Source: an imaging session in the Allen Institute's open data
# In upper visual cortex, a grating changes which cells fire more than how much the layer fires

High-contrast stripes drifting across a whole screen are the standard way to excite visual cortex. In this mouse, while it sat still, they raised the summed activity of layer 2/3 excitatory neurons by only about 15%, on average, over the grey screen shown between them. Slow, fine stripes doubled it, but stripes of medium width drifting quickly made the layer quieter than no stripes at all.

Yet these neurons saw very well. More than nine in ten distinguished one grating from another, and their joint activity identified which of 100 gratings was on the screen on 73% of single presentations. Each grating switched on a small group of cells and switched off others that had been active on the grey screen. The balance between the two depended on the size and speed of the pattern, on the place in the cortex, and on whether the mouse was running.

## The circuit and the experiment

Layer 2/3 of primary visual cortex takes input from layer 4 and the thalamus, and sends the result to higher visual areas and to deeper layers. Its pyramidal cells excite one another and recruit several kinds of inhibitory neuron. Two matter here, both known from other work. Somatostatin cells pool excitation over a wide area and suppress responses to large patterns (Adesnik et al., 2012). VIP cells inhibit the somatostatin cells, and are most active during running and at low contrast (Millman et al., 2020). Neither type was recorded, so every mechanism offered below is an inference.

The animal was a four-month-old female whose Cux2-expressing excitatory neurons made the calcium indicator GCaMP6f. A two-photon microscope followed 844 cell bodies about eleven times a second for 68 minutes. They lay at four sites in primary visual cortex, each 400 µm across and imaged at two depths: 429 "upper" cells near 145 µm and 415 "lower" cells near 250 µm. "Activity" below means firing inferred from calcium. "Fluorescence change" is the calcium signal itself, relative to baseline.

The head-fixed mouse had no task and was free to run on a disc. For ten minutes, small striped patches appeared for a quarter of a second each at 81 positions. Then came 1,500 full-screen gratings at 80% contrast, each lasting one second and followed by 1.25 seconds of grey. They combined four orientations, five stripe widths (from coarse, 0.02 cycles per degree, to fine, 0.32) and five drift rates (1 to 15 Hz). The mouse rested through 986 gratings and ran through 371, in bouts near the beginning and the end. Pupil and eye position were not available.

The logged stimulus times were evidently one second late throughout, since cells appeared to recognise randomly ordered stimuli before they were shown. Times here allow for this.

## Nearly every cell is selective, and few answer at once

Of the 844 cells, 94% were tuned, meaning that their response depended reliably on which grating was shown. For about half, the grating explained more than a tenth of the variation between trials. These strongly tuned cells were choosy. The typical one exceeded half its peak response for just 3 to 5 of the 100 gratings, and lost most of that response when the stripes were turned by 90 degrees. Slow drift was favoured: 47% of tuned cells preferred 1 Hz and 7% preferred 15 Hz.

At rest, a typical grating drove only 3% of the cells to a fluorescence change above 20%. Even so, three quarters of the cells brightened reliably to their own favourite gratings, and just 13 were neither excited nor suppressed by anything shown. A cell that looks unresponsive under one grating is therefore usually waiting for another. The likely cause is a high firing threshold, held up by inhibition, which only well-matched input can cross. Cells that never fire are hard to detect by calcium imaging, so the true silent fraction may be larger.

## One cell in five prefers the grey screen

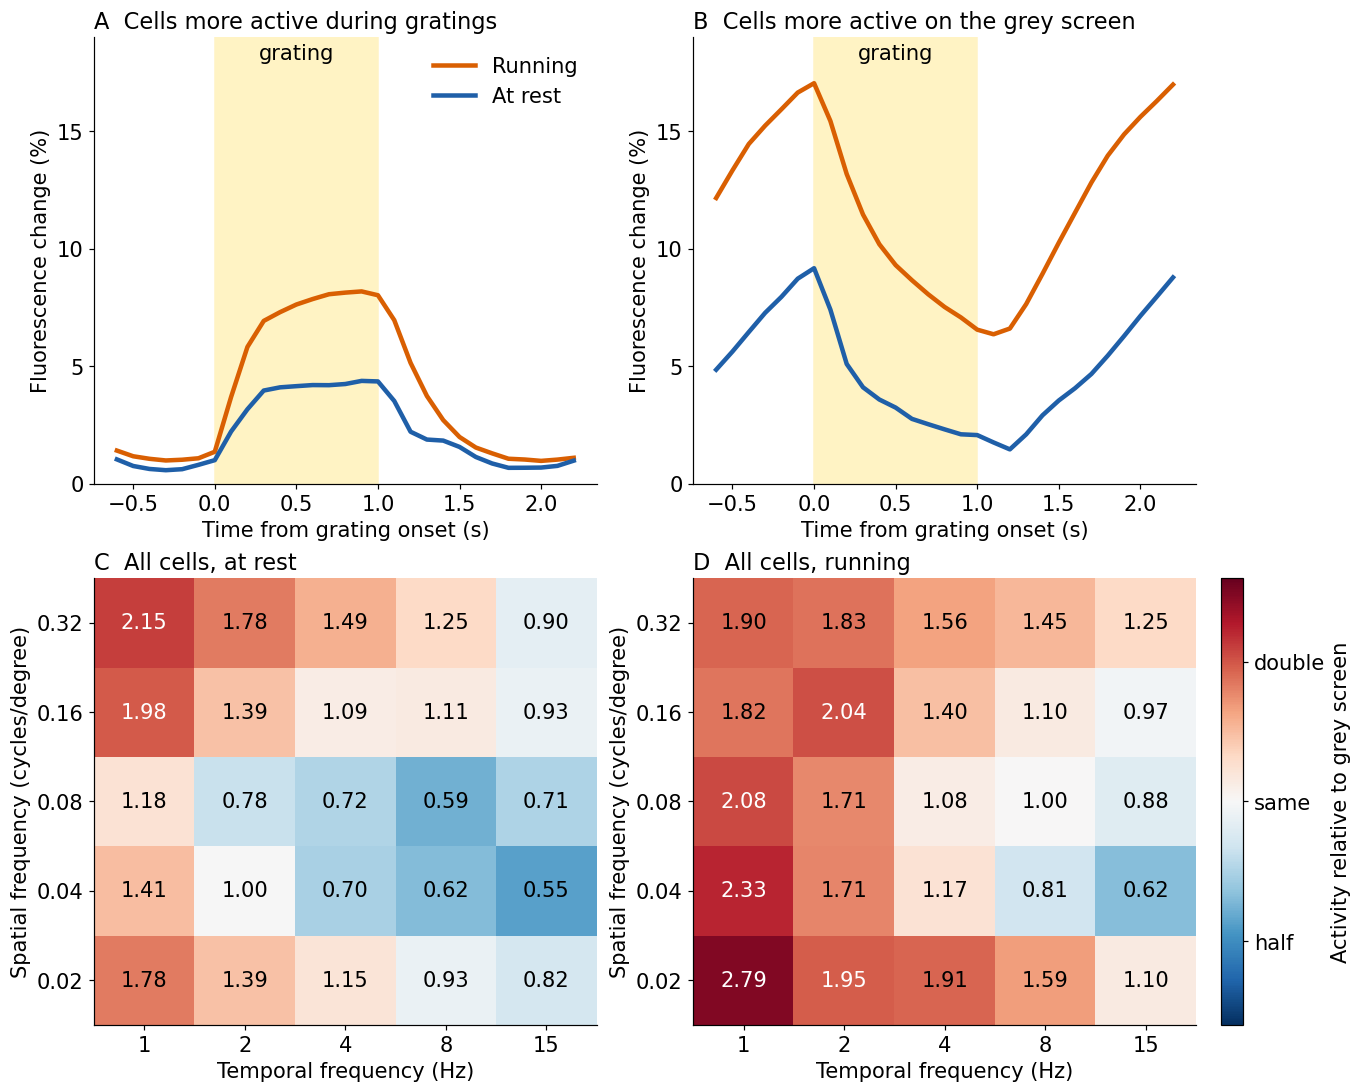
At rest, 47% of cells were on average brighter during gratings than late in the grey gaps, and 20% did the reverse (panels A and B). In the grey-preferring cells, a grating cut activity to 28% of its grey level, measured on trials separate from those that identified them. Their fluorescence fell within a few tenths of a second of grating onset, then climbed through most of the gap until the next grating cut it off.

The climb looks like anticipation, but steady firing released from suppression explains it more simply. These cells were already three times as active as the others in the ten seconds of grey before the first full-screen grating. They were still more than twice as active during the minute of grey after the last one; the mouse ran in both periods. Nor were they blind to gratings: about two thirds had a favourite that lifted them above their grey level, and a third did so reliably.

They were not created by subtracting the glow of the neuropil, the mesh of axons and dendrites around each cell body, because 16% of cells still preferred grey with none of it removed. Their share varied from 11% to 36% among the four sites.

Losses in these cells offset much of the gain in the others. Summed activity during gratings was 1.15 times the grey level at rest, ranging from 0.9 to 1.6 among the sites. Mean fluorescence gave a larger ratio, about 1.4, whereas large calcium transients began equally often during gratings and gaps, about 1.4 times per cell per minute. The probable mechanism is shared inhibition: a grating excites the few cells that match it and recruits interneurons that inhibit nearly everyone. That inhibition shows most clearly in cells with ongoing firing to lose. In the same mouse line, Millman and colleagues found that layer 2/3 as a whole responds more to low contrast than to high.

## Medium stripes quieten the layer most

Mouse visual cortex is usually probed with stripes near 0.04 cycles per degree, which are considered close to ideal. Here the resting layer had a trough at about that width (panel C above). From coarsest to finest, the five widths produced 1.23, 0.85, 0.81, 1.29 and 1.53 times the grey level of activity. Eight of the 25 combinations of width and drift rate pushed the layer significantly below grey, and seven of those were at 0.04 or 0.08 cycles per degree. The lowest reached 0.55, whereas slow, fine stripes reached 2.15.

The quietened layer still carried information. Its activity identified the exact grating on 62% of resting presentations of those eight combinations, where chance is 1%. The trough was also not a shortage of cells that like medium stripes, since 41% of tuned cells preferred one of those two widths. It was present early and late in the session and became shallower during running (panel D). It was not universal, however. At the site that viewed the middle of the screen, coarse stripes did no better than medium ones. At another, fast medium stripes only brought activity down to the grey level.

One guess is that medium stripes are indeed the most effective input, but are even more effective at recruiting inhibition. The grey-preferring cells fit this idea only at slow drift. At 1 Hz they kept 37% of their activity under stripes of 0.08 cycles per degree, against about 60% under the coarsest or finest. At 4 Hz and above, every width but the finest cut them alike, to about a fifth. Fast medium stripes thus lowered the total by suppressing these cells while leaving the rest, taken together, at their grey level.

## A small patch does what the full screen cannot

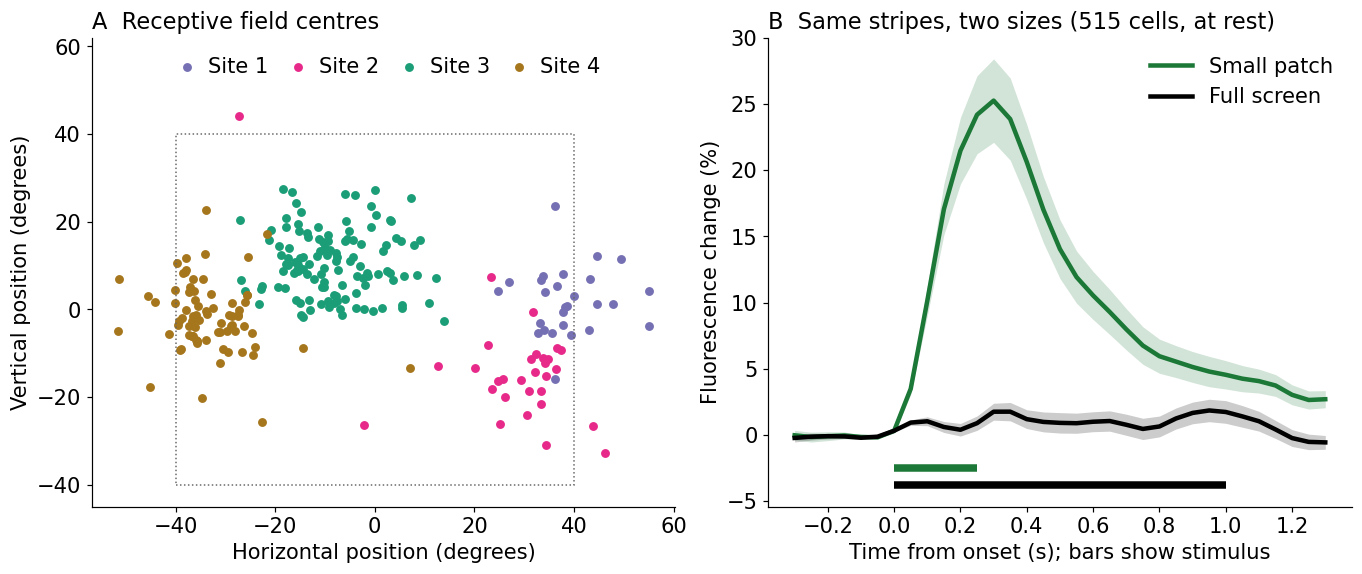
The patches revealed a receptive field, a region of space that drives the cell, in 61% of cells. Well-mapped fields were typically 17 degrees wide at half height. The four sites viewed different parts of the scene, spread over more than 70 degrees horizontally (panel A; the dotted square is the area tested).

The patches contained stripes of 0.08 cycles per degree drifting at 4 Hz, a pattern that also appeared at full size. At rest, the 515 cells with receptive fields gave a mean fluorescence change of 23% to their best patch, measured on separate trials. To the same stripes at the same orientation filling the screen, they gave 1.2% (panel B). Strong responders inflate the mean, but the medians tell the same story, 5.5% against 0.6%, and three quarters of the cells preferred the patch.

Patches came first in the session, so fatigue or slipping focus could have mimicked this. They cannot explain most of it. The same cells still gave 22% over the course of their own favourite full-screen grating. Comparing only the last five minutes of patches with the first thirteen minutes of gratings left a fourfold difference, 24% against 5.7%. The mouse ran through most of those early gratings, and running is known to weaken suppression by large stimuli (Ayaz et al., 2013).

This is the signature of surround suppression. Medium stripes can drive these cells hard, but extending the stripes beyond the receptive field removes nearly all of the response. Somatostatin cells are the established candidate. The same suppression may make the trough, but patches came in only one stripe width, so it is unknown whether coarse and fine stripes escape it.

## The layer keeps a trace of the last grating

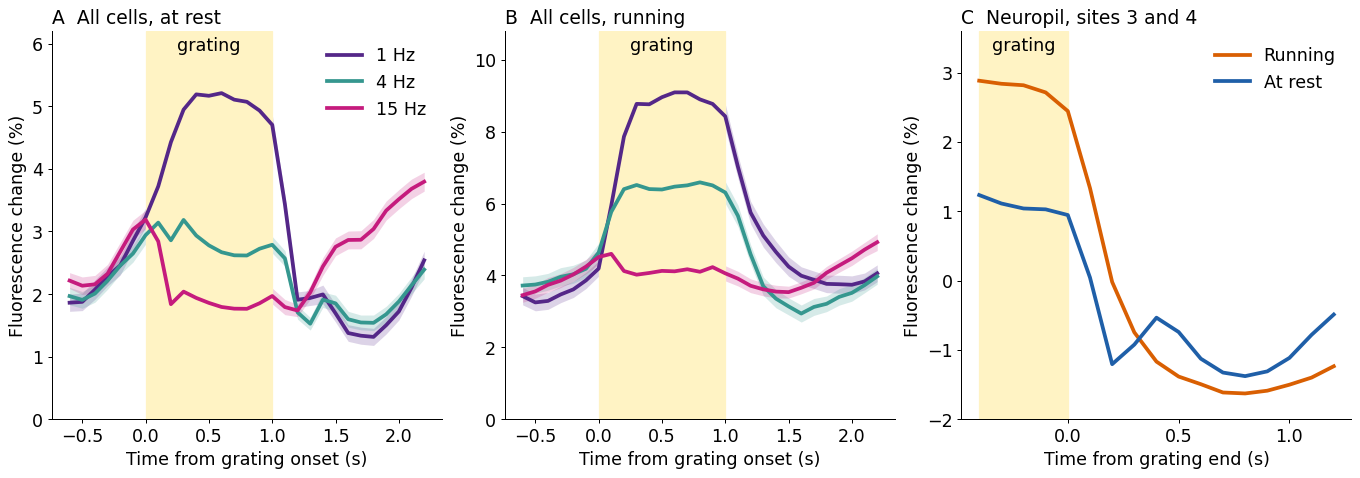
During a grating, slow drift produced about twice the activity of fast drift. Afterwards the order reversed (panel A). Between 0.5 and 1.1 seconds after the stripes vanished, with the screen identically grey, the resting layer was 41% more active after a 15 Hz grating than after a 1 Hz one. Shuffled trials gave differences within about 9%. The reversal appeared at both depths of all four sites and in 77% of cells, but shrank to 10% or less during running (panel B). A little of it reached the next grating, whose response was 6% below average after 1 Hz and 4 to 7% above average after 8 or 15 Hz.

Tired cells are an unlikely explanation. The difference was just as large, 46%, in cells that had shown no detectable firing during the preceding grating. A chance large population response did not predict a quieter gap either. Dimming by blood flow is unlikely to be the whole cause, because the rate of large calcium transients also differed. The trace more probably lies in something the cells share, such as adapted input or slowly fading inhibition. The gaps after 1, 2 and 4 Hz were alike, which hints at rebound after fast gratings, but without a long resting baseline this cannot be separated from suppression after slower ones.

Only 3 to 5% of cells gave a distinct burst when gratings ended. The neuropil showed a more collective reaction. At rest it dropped to a trough 0.2 seconds after slower gratings ended and, at two sites, bounced back at 0.4 seconds (panel C). During running it decayed smoothly. The bounce resembles one cycle of the 3 to 5 Hz rhythm that visual stimuli can trigger in mouse cortex (Einstein et al., 2017), though imaging at this speed cannot establish a rhythm.

## A hundred micrometres changes what cells prefer

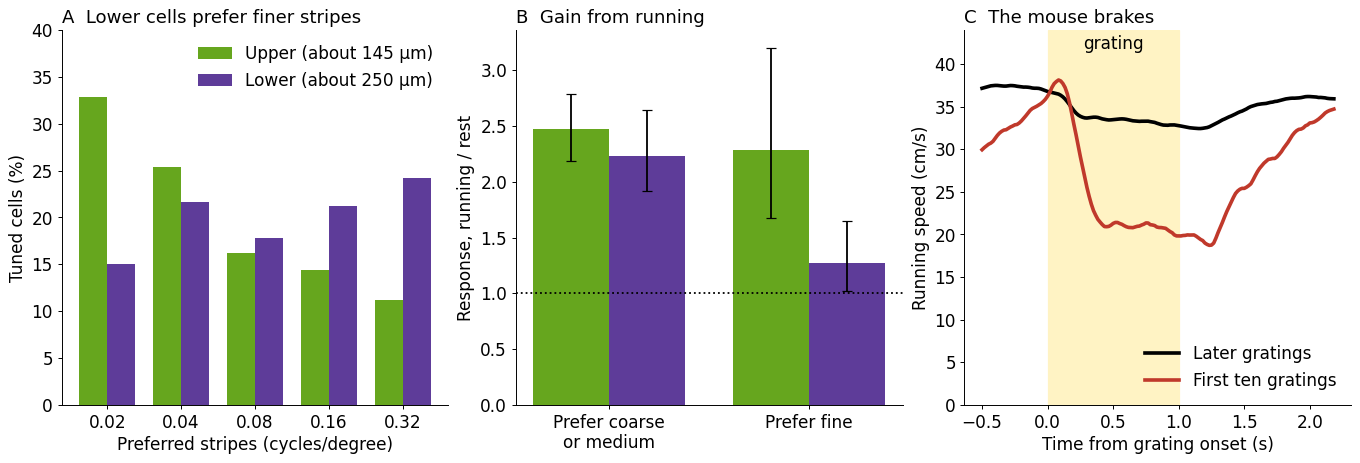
Layer 2/3 is often treated as one population, but its upper and lower cells favoured different scales (panel A). The coarsest stripes were best for 33% of tuned upper cells and 15% of lower ones. The two finest widths were best for 26% of upper cells and 45% of lower ones. The shift appeared at all three sites with a good sample at both depths, and held among cells with similar response sizes. The remaining site had only 16 lower cells and showed no clear difference. Within a site, sideways distance hardly mattered: close neighbours at one depth were scarcely more alike in preferred width than randomly chosen cells.

Lower cells reached half their peak response about 50 ms after upper cells, although their signals also decayed more slowly, so calcium handling could contribute. They were also about twice as active on the grey screen. At rest, gratings raised upper-cell activity to 1.45 times the grey level and left lower-cell activity at 1.01, but this contrast came from only two of the four sites.

Other work found that responsiveness rises steeply with depth (O'Herron et al., 2020). Here the tuned fraction was 94% at both depths, perhaps because the wide range of gratings offered something to nearly every cell. A plausible guess is that lower cells inherit fine detail from nearby layer 4, while upper cells draw more on coarser signals arriving through layer 1.

## Running doubles responses, but unevenly

Strongly tuned cells responded twice as much to their preferred gratings during running as at rest, and 77% of them increased. The gain was 2.4 early in the session and 1.5 late. It thus returned when the mouse resumed running after some forty mostly still minutes, which slow drift alone cannot explain. Gratings now lifted the layer to 1.47 times the grey level, and the population identified them on 78% of trials, against 70% at rest. Fast fluctuations in the neuropil, between 1 and 4 Hz, shrank by about a third, as expected of an aroused cortex.

A gain of this size is well known (Niell and Stryker, 2010). Its distribution was unexpected. Running has been reported to favour cells that prefer fine detail (Mineault et al., 2016). Here the lower cells preferring fine stripes gained least, 1.3-fold (95% interval 1.0 to 1.7), while the other three groups gained 2.2- to 2.5-fold (panel B above). The shortfall appeared at each of the three well-sampled sites, and both early and late. Among upper cells preferring fine stripes, too, the typical cell gained only 1.5-fold. The pattern was noticed after the fact in one animal and needs confirming.

If running works through VIP cells that relieve inhibition, the cells least held back at rest would have least to gain. That could describe the cells that prefer fine stripes. But running did not simply abolish suppression, and it is known to raise somatostatin responses to such gratings as well (Millman et al., 2020). The grey-preferring cells nearly doubled their activity in the gaps, and gratings still cut it to the same 28%.

The gratings also acted on the mouse (panel C). About 0.2 seconds after one appeared, the running animal braked, by 13 cm/s over the first ten gratings and by 4 cm/s thereafter. It braked more for the three finer widths than for the two coarser ones, 6.3 against 2.0 cm/s, and still braked for the finest, which it evidently detected. For the same stripes, the layer's response was much the same whether the mouse slowed or held its pace.

## What this adds up to

In this mouse, total activity in layer 2/3 was a poor guide to how much the cortex was seeing. A pattern that filled the screen could lower the total while remaining easy to identify, and the same pattern confined to a small patch could drive cells strongly. The total varied fourfold with stripe width and drift rate, but on average gains in some cells were largely offset by losses in others. The layer signalled mainly through the identity of the active cells, with running raising the level.

These are observations from one session. The focus drifted by 10 to 26 µm over the hour, calcium imaging misses many isolated spikes, and running cannot be separated from arousal or eye movements. "Grey" mostly means a short gap between gratings, not a fully settled baseline. The clearest test of the proposed mechanism would be to record somatostatin cells under the same gratings. If they make the trough, they should respond best to the medium, fast stripes that leave their excitatory neighbours quietest.

